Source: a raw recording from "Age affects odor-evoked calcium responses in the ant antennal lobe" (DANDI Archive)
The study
The authors image calcium in the antennal lobe of living clonal raider ants (Ooceraea biroi) during odour stimulation, to ask whether odour coding differs between young, nurse-like ants (about two weeks old) and older, forager-like ants (about two months old). Five general odorants, two alarm pheromones and the paraffin oil solvent were tested; odours were at 3% or 48%.

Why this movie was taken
It is one trial of many, not chosen for what it shows. A 60-day-old worker received 48% 4-methyl-3-heptanol (alarm pheromone), triggered from 2.4 to 7.4 s. The same ant has another trial with this odour. GCaMP6s in Orco-positive olfactory sensory neurons reports calcium in their axons in the glomeruli. Two-photon, right antennal lobe; up is lateral, right anterior, though the picture may be rotated or mirrored. Top row: mean of 4 planes 25-70 µm deep; bottom: 85-130 µm; glomeruli outside these planes are missed. Left: fluorescence, contrast set per row. Right: dF/F against the first 3 volumes (dark grey no change, brighter a rise, black a fall). 40 volumes, 1.21 s apart, 0-47.18 s; 0.385 µm per pixel. Planes are aligned in x and y only: depth shifts can cause flicker or mottling, and bleaching slow dimming.

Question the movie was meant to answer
Does calcium in the imaged parts of the lobe change around the odour stimulus, and if so where, when and for how long?

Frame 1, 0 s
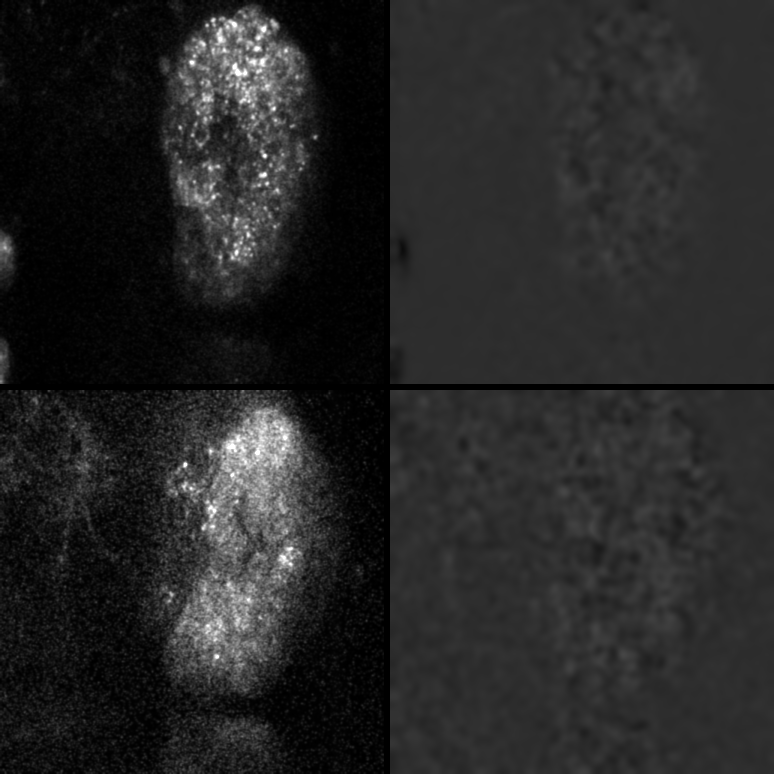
The antennal lobe is the ant's first olfactory relay, and at this moment it is at rest, 2.4 s before the odour is triggered. Orco-positive olfactory sensory neurons in the antenna send axons here. In insects generally, neurons sharing a receptor converge on the same glomerulus, where they excite projection neurons and local interneurons. An odour that opens the receptor-Orco channels makes these neurons fire, and calcium entering their terminals brightens GCaMP6s. The signal is therefore sensory input, not the lobe's output.

Labelled axons fill an elongated lobe, densest around its rim in the shallower planes. The darker core there probably holds unlabelled interneuron and projection-neuron processes. The deeper planes look hazier, and resting brightness reflects reporter amount and optical access as well as calcium, so the bright specks need not be active terminals. The dF/F map shows only faint mottling with no coherent glomerulus-sized rise, though this volume is part of its own baseline and should sit near zero.

The trial asks whether 4-methyl-3-heptanol, an alarm pheromone, drives a reproducible subset of glomeruli in this older worker. Earlier work in this species found that alarm pheromones activate only a few glomeruli, so a response here could be small and local.

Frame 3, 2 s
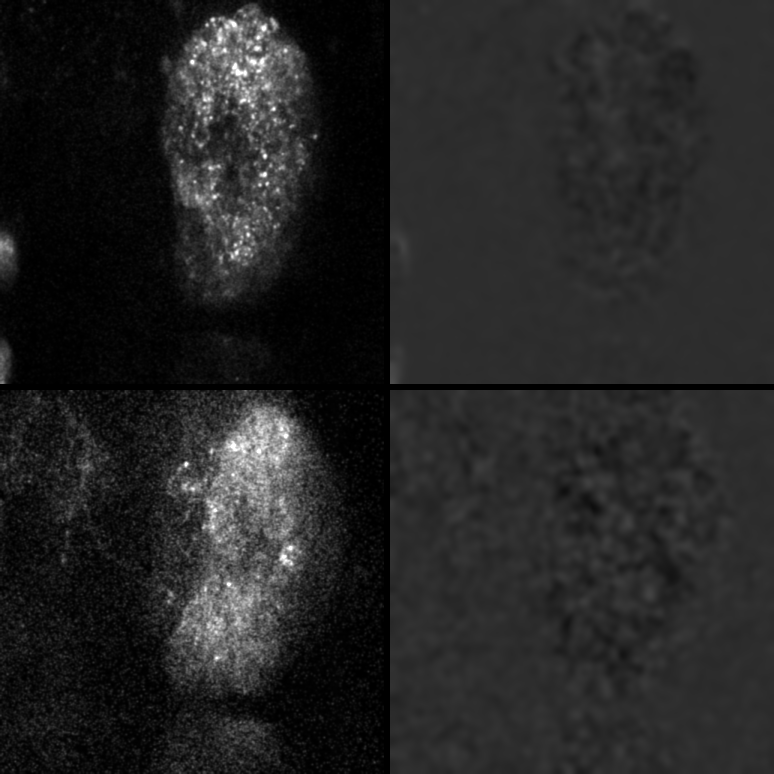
The receptor neurons' terminals show no odour-evoked calcium rise yet: no glomerulus-sized patch brightens in either depth range. This volume falls almost exactly at the odour trigger (2.4 s). The vapour must still travel to the antenna, enter the sensilla and open receptor-Orco channels before spikes carry calcium into the lobe, so silence here says nothing about whether this worker's neurons detect the pheromone.

The labelled neuropil is a few percent dimmer than in the first volume, by about the same amount in the shallower and deeper planes. The dimming is spread across the lobe rather than confined to glomeruli, as early bleaching would be, perhaps with a very small movement, since a bright structure outside the lobe has shifted slightly too. Inhibition of the sensory terminals need not be involved. Because this volume is part of the baseline, its dip slightly lowers the reference, so later faint, lobe-wide brightening should be read cautiously.

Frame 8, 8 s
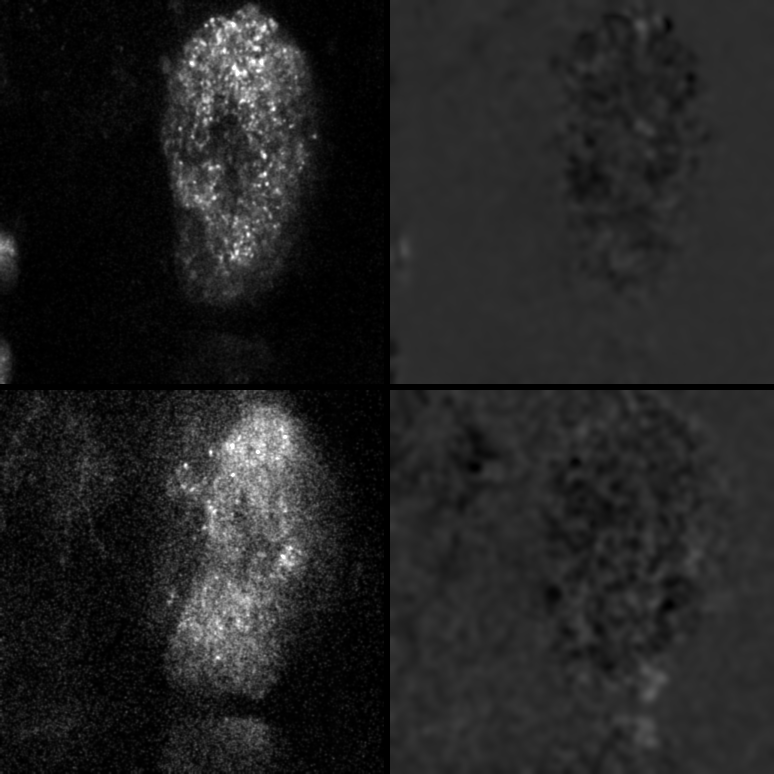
The receptor neurons give no widespread calcium response to the alarm pheromone, but a small local one begins as delivery ends. A patch at the medial end of the deeper lobe, beside the dark gap, starts to rise at about 6-7 s and is clearly above baseline at 8 s, with its fluorescence up roughly 40%. It is about 8-10 µm across, the size of a glomerulus, and probably marks terminals of neurons sharing a pheromone-sensitive receptor. The delay of about 5 s from the trigger fits vapour delivery plus GCaMP6s's slow rise.

A second patch rises almost in step across the gap. The gap there probably marks the midline, so this labelled tissue may be the left antennal lobe and the patch its matching glomerulus. The facing edge across the gap stays in place and the gap stays dark, so a displaced boundary explains the pair poorly. The same two patches rise at the same time in this ant's other trial with this odour, but not in its ethanol trial.

A weaker spot brightens at the lateral end of the shallower lobe. Elsewhere the lobe is slightly below baseline; a flank patch in the shallower planes has been dim since about 5 s, and fine processes outside the deeper lobe fade, which fits drift in depth and bleaching.

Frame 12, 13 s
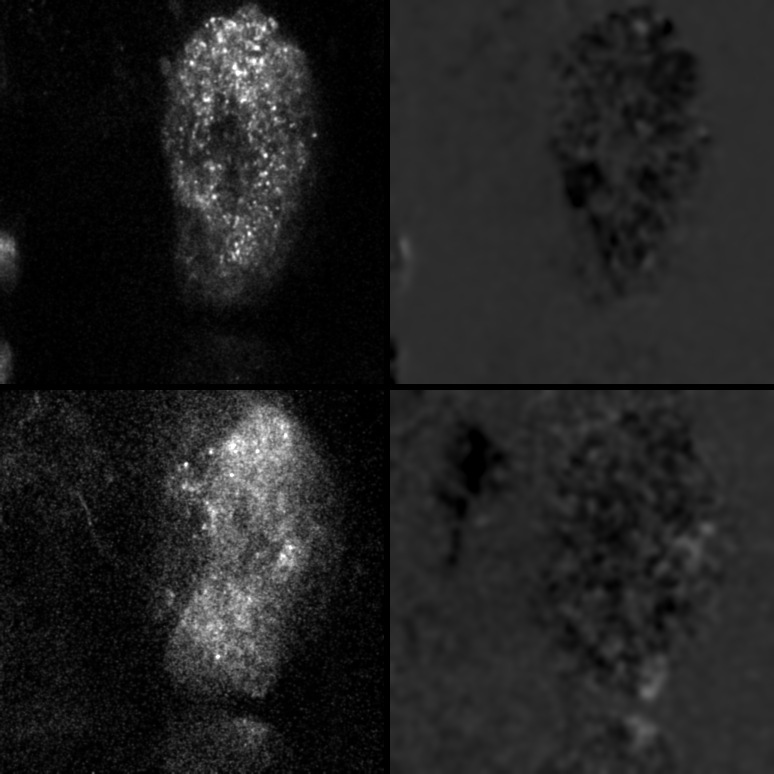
The pheromone-driven input to the patch beside the gap continues about 6 s after the trigger closes. The patch grows a little to about 11 s and then holds, and its partner across the gap does the same. The lobe is nearly still over this interval, so the pair is unlikely to be made by movement. Pheromone lingering at the antenna, sustained receptor firing and slow calcium clearance could each prolong it.

A second weak rise builds from about 10 s along the flank of the deeper lobe, near the cluster of bright terminals. It may be later or weaker input to another glomerulus: a rise at the same place also follows this odour in the ant's other trial, but not ethanol. The small spot at the lateral end of the shallower lobe is strongest at about 10 s and then weakens.

Other changes are losses. The region of fine processes outside the lobe fades steadily into a dark, tailed shape while a thin fibre becomes distinct nearby, and the dim flank patch in the shallower lobe deepens by 13 s. Gradual drift in depth best links these, with some bleaching; the flank patch also dims in the ethanol trial, so it need not be inhibition by the pheromone.

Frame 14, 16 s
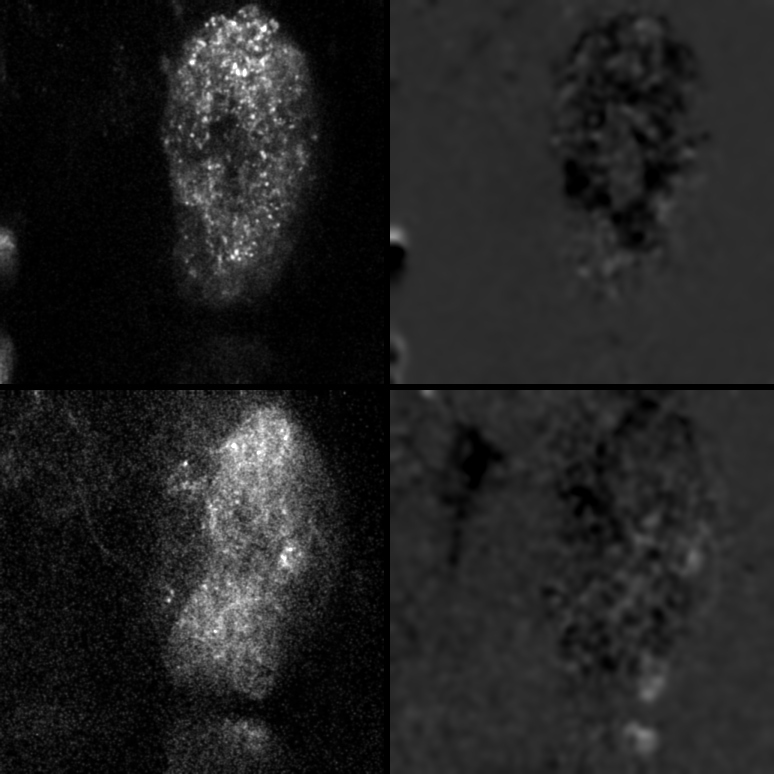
The brain shifts at about 15 s, roughly 7 s after the odour trigger closed, while the two responding patches facing each other across the gap stay active. The labelled structures well outside the lobe now pair a raised edge with a darkened one, the mark of an object that has moved rather than of calcium entering it. Over the same interval the long thin fibre beside the deeper lobe changes its visible course, and several bright specks along the facing flank fade, so some tissue has probably moved in depth as well.

Much of the lobe's new pattern fits this movement. The shallower terminals dim in patches along the flanks while a faint, grainy rise appears at the end nearest the gap; the deeper lobe darkens on one flank and lightens slightly toward the other. The two patches across the gap keep their places and brightness, the far one now more compact. They were raised before this shift, so it did not create them, and prolonged pheromone input remains the better reading. The weaker rise by the bright terminal cluster also persists, though its shape can no longer be trusted.

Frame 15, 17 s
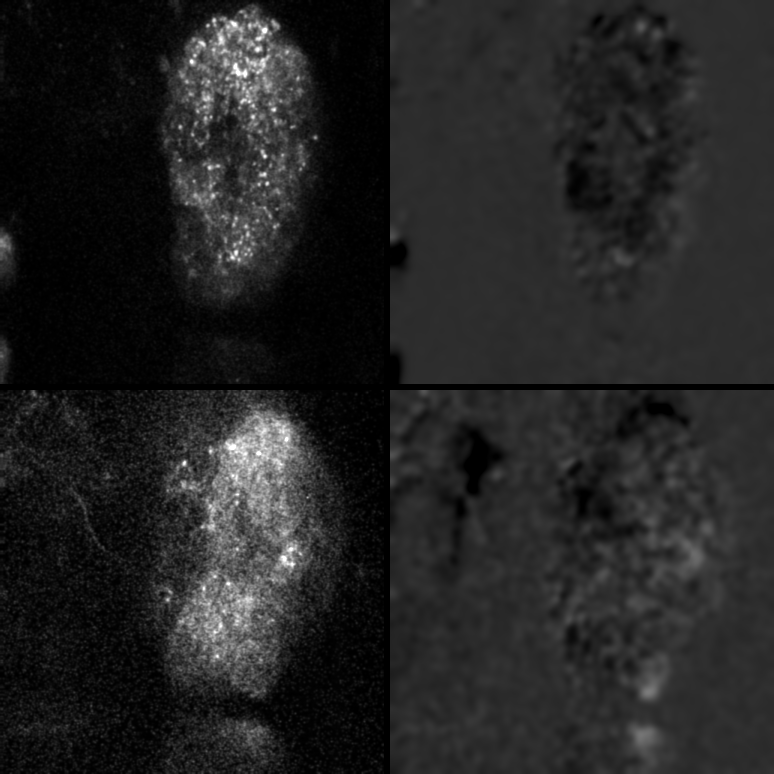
The brain moves again, toward a new position rather than back to its starting one, about 10 s after the odour trigger closed. In a single volume the structure outside the shallower lobe withdraws, so that its raised edge nearly disappears and it falls below baseline. A dark crescent deepens at the deeper lobe's lateral end, the fine processes outside look less like their starting pattern, and many deeper terminals look slightly brighter. Changes shared by the lobe and objects outside it point to motion, perhaps a muscle contraction or the pulsing of haemolymph, rather than to widespread sensory firing.

The responding pair across the gap brightens a little more, and the rise near the bright terminal cluster roughly doubles. Both probably combine pheromone-driven calcium with the general brightening of the deeper lobe as other tissue comes into the imaged planes. The dim flank patch in the shallower lobe remains, less deep than before.

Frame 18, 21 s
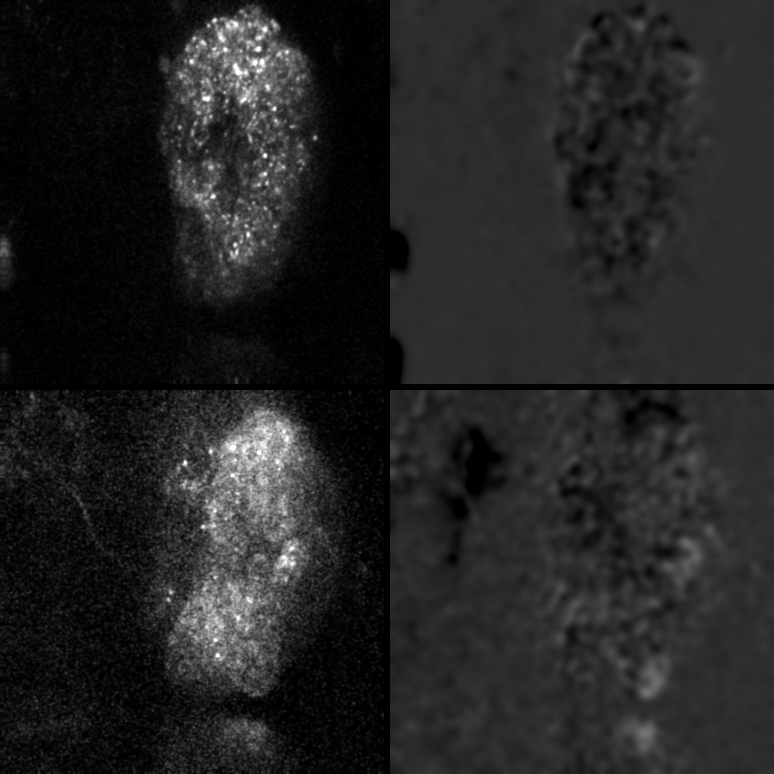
The pair of patches across the gap stays active about 13 s after the odour trigger closed, while the brain settles in a new position. The structures outside the shallower lobe withdraw further at 18 s and then hold still, the crescent at the deeper lobe's lateral end stays dark, and successive volumes resemble one another again. The deeper terminals brighten broadly along one flank at 18 s, then subside into mixed light and dark mottling by 21 s. Such a shared change fits tissue entering the imaged planes better than input to particular glomeruli.

The rise by the bright terminal cluster peaks around 18 s and shrinks to a crescent with a darker area beside it, so motion shapes it strongly. It began before the brain moved, however, so weak pheromone input to a glomerulus there probably contributes. The faint rise in the shallower lobe near the gap has gone, so it was not sustained input. The pair across the gap remains strongly raised, which suggests long-lasting activity or slow calcium clearance, although the new tissue position may enhance it.

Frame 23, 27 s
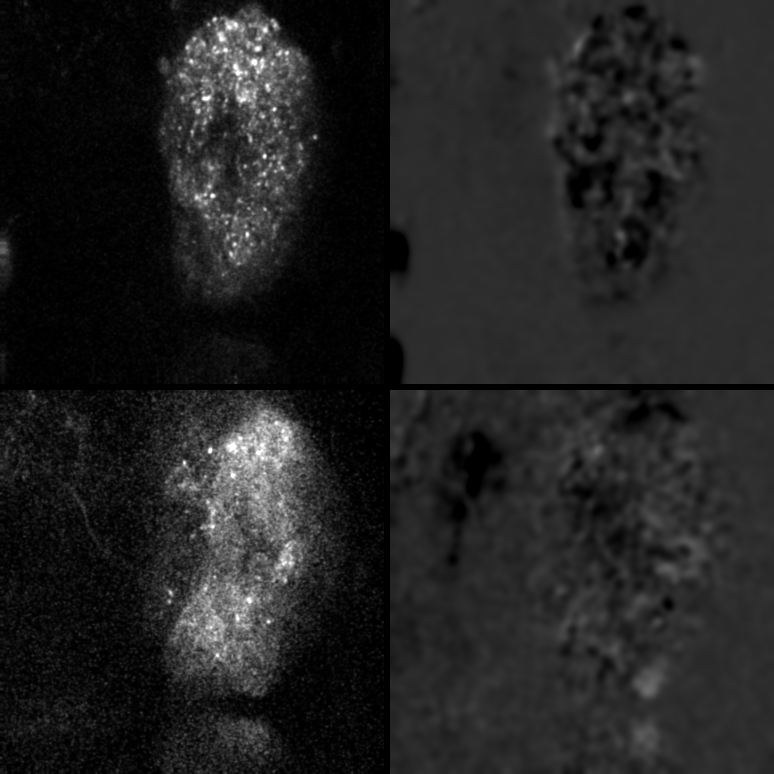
The pair across the gap remains raised nearly 20 s after the odour trigger closed but fades slightly, and no new pheromone response appears. Both patches are somewhat weaker by 22-27 s. They hold their places while the crescent at the lobe's far end weakens and returns between volumes, so brief movement alone explains them poorly. Slowly decaying calcium in the terminals fits, although the new tissue position and bleaching make the rate of decay uncertain.

The rise by the bright terminal cluster also declines while changing shape. The small spot at the lateral end of the shallower lobe has fallen back to baseline or below. The shallower terminals otherwise darken further, in coarse blotches along the flanks and toward the end nearest the gap by 27 s, while their bright specks remain visible. The altered tissue position plus bleaching explains this better than inhibition.

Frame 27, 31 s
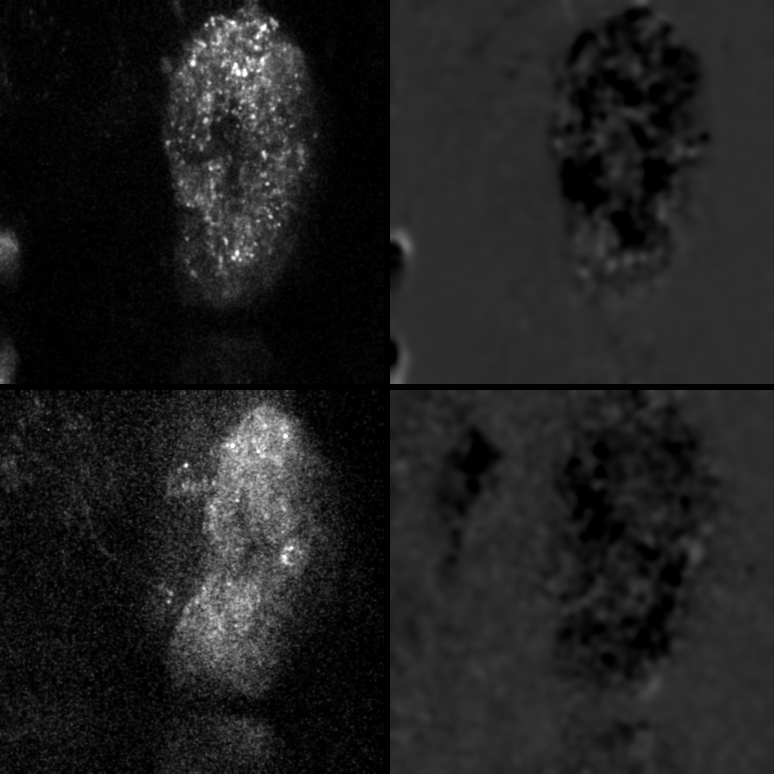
The brain jumps abruptly between 30 and 31 s, leaving the position it had held since about 18 s and swinging back toward its original one, about 24 s after the odour trigger closed. In one volume, terminals across both depth ranges dim, and the shallower lobe's unlabelled core changes outline as different bright specks come into view. Deeper specks blur or vanish, and the long fibre outside the lobe fades. The structures outside the shallower lobe spread out again, slightly past their starting extent, and regain a raised edge beside a dark one. A muscle contraction could do this. Inhibited terminals would not move tissue outside the lobe.

The responding pair across the gap is still clearly raised through 30 s. With the jump, the near patch shrinks to a trace and the far one nearly disappears. Sensory calcium would not be expected to collapse together with the whole field in one volume, so the sudden loss is mainly the change in depth. The position held from 18 to 30 s may have made the pair look stronger, and this one may hide part of it.

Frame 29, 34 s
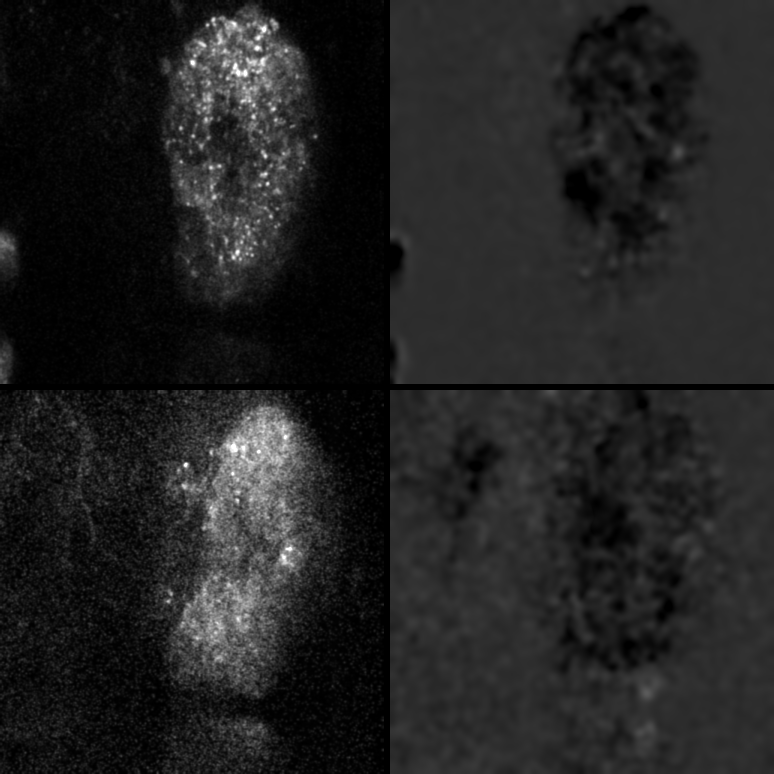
The brain settles over about two volumes, more slowly than it jumped, and the responding pair across the gap comes back into view about 27 s after the odour trigger closed. By 34 s the raised edge on the structures outside the shallower lobe has gone, the long fibre beside the deeper lobe is distinct again, and the loss among the fine processes has eased. The shallower terminals recover much of their abrupt dimming as the grainy rise near the gap shrinks to a few specks. These shared reversals support motion over a change in sensory firing.

The tissue now lies closer to its original position, but the dark flank patch in the shallower lobe and a broad dim area in the deeper lobe remain, probably from residual drift plus bleaching.

The pair reappears, faintly at 33 s and more clearly at 34 s, at roughly half its level at 13 s, when the tissue was in a similar position. Decaying pheromone-evoked calcium, still above baseline, would look like this. The edge of the gap has not moved, so a displaced boundary is a poor alternative.

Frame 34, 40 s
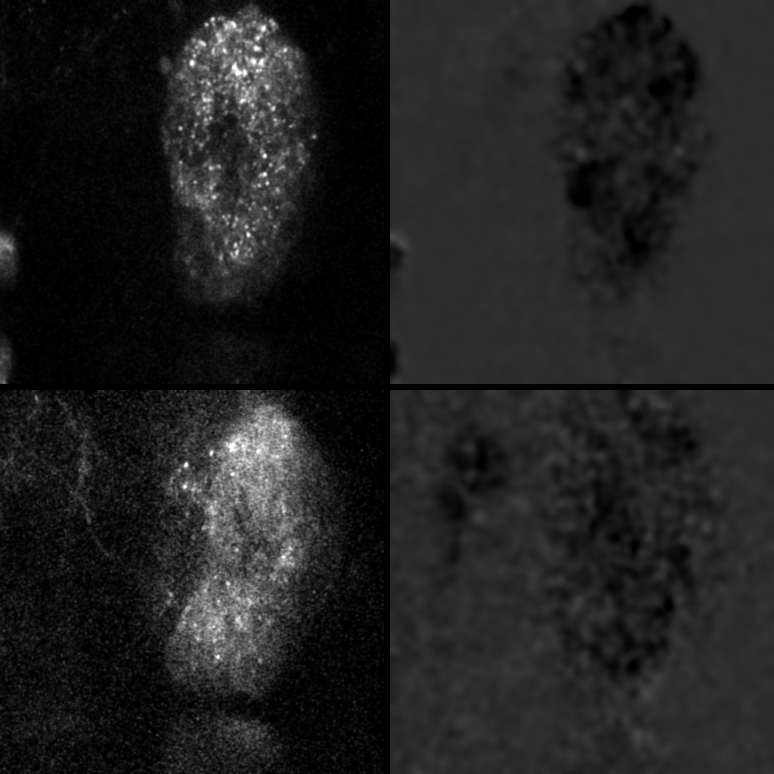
The receptor neurons' local response is nearly over 33 s after the trigger closed; small movements of the brain continue over a stable, slightly dim background. Outside the deeper lobe, the branched fibre sharpens by 36 s and its core rises briefly above baseline inside a dark surround, then sinks back below baseline by 40 s although its outline stays visible. A fibre passing into and out of the imaged depth fits better than a calcium transient, because the surrounding loss comes and goes with it. At 40 s the structures outside the shallower lobe regain a faint raised edge, suggesting another small shift.

Across the gap, the far patch fades almost to baseline at 36 s while the near one remains, and only faint traces of both are left at 40 s. The far patch flickers back weakly at 39 s, so the order of fading is uncertain at these low levels. Slow clearance of pheromone-evoked calcium probably explains the fade, with drift and bleaching adding to it.

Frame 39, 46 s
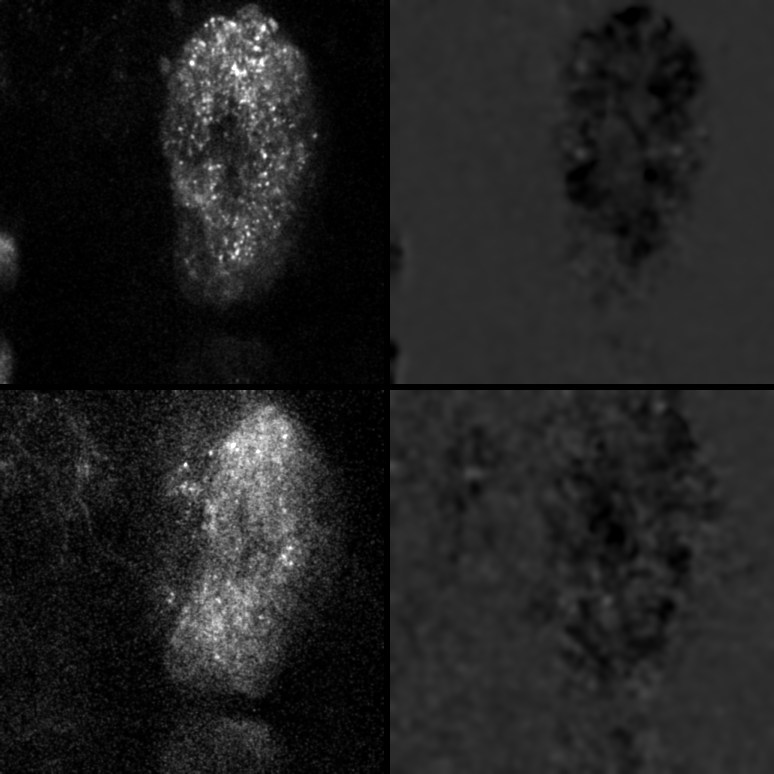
The receptor neurons show no new odour-locked response up to 39 s after the trigger closed; tissue outside the lobe makes another excursion and returns. From 41 to 45 s the fine processes outside the deeper lobe drop well below baseline, deepest around 42-44 s, while the structures outside the shallower lobe show a raised edge. Both changes largely reverse together in one volume by 46 s, when the core of the branched fibre is again close to baseline. This shared timing fits a contraction or haemolymph-driven shift, partly in depth. Because the fibre loss nearly disappears, movement explains it far better than bleaching.

The shallower flank patch and the deeper core stay dim, from residual displacement, bleaching or both. Across the gap, the far patch is gone and only a trace of the near one remains, so the pheromone-driven calcium there has returned almost to baseline. Motion could have hidden other small responses.

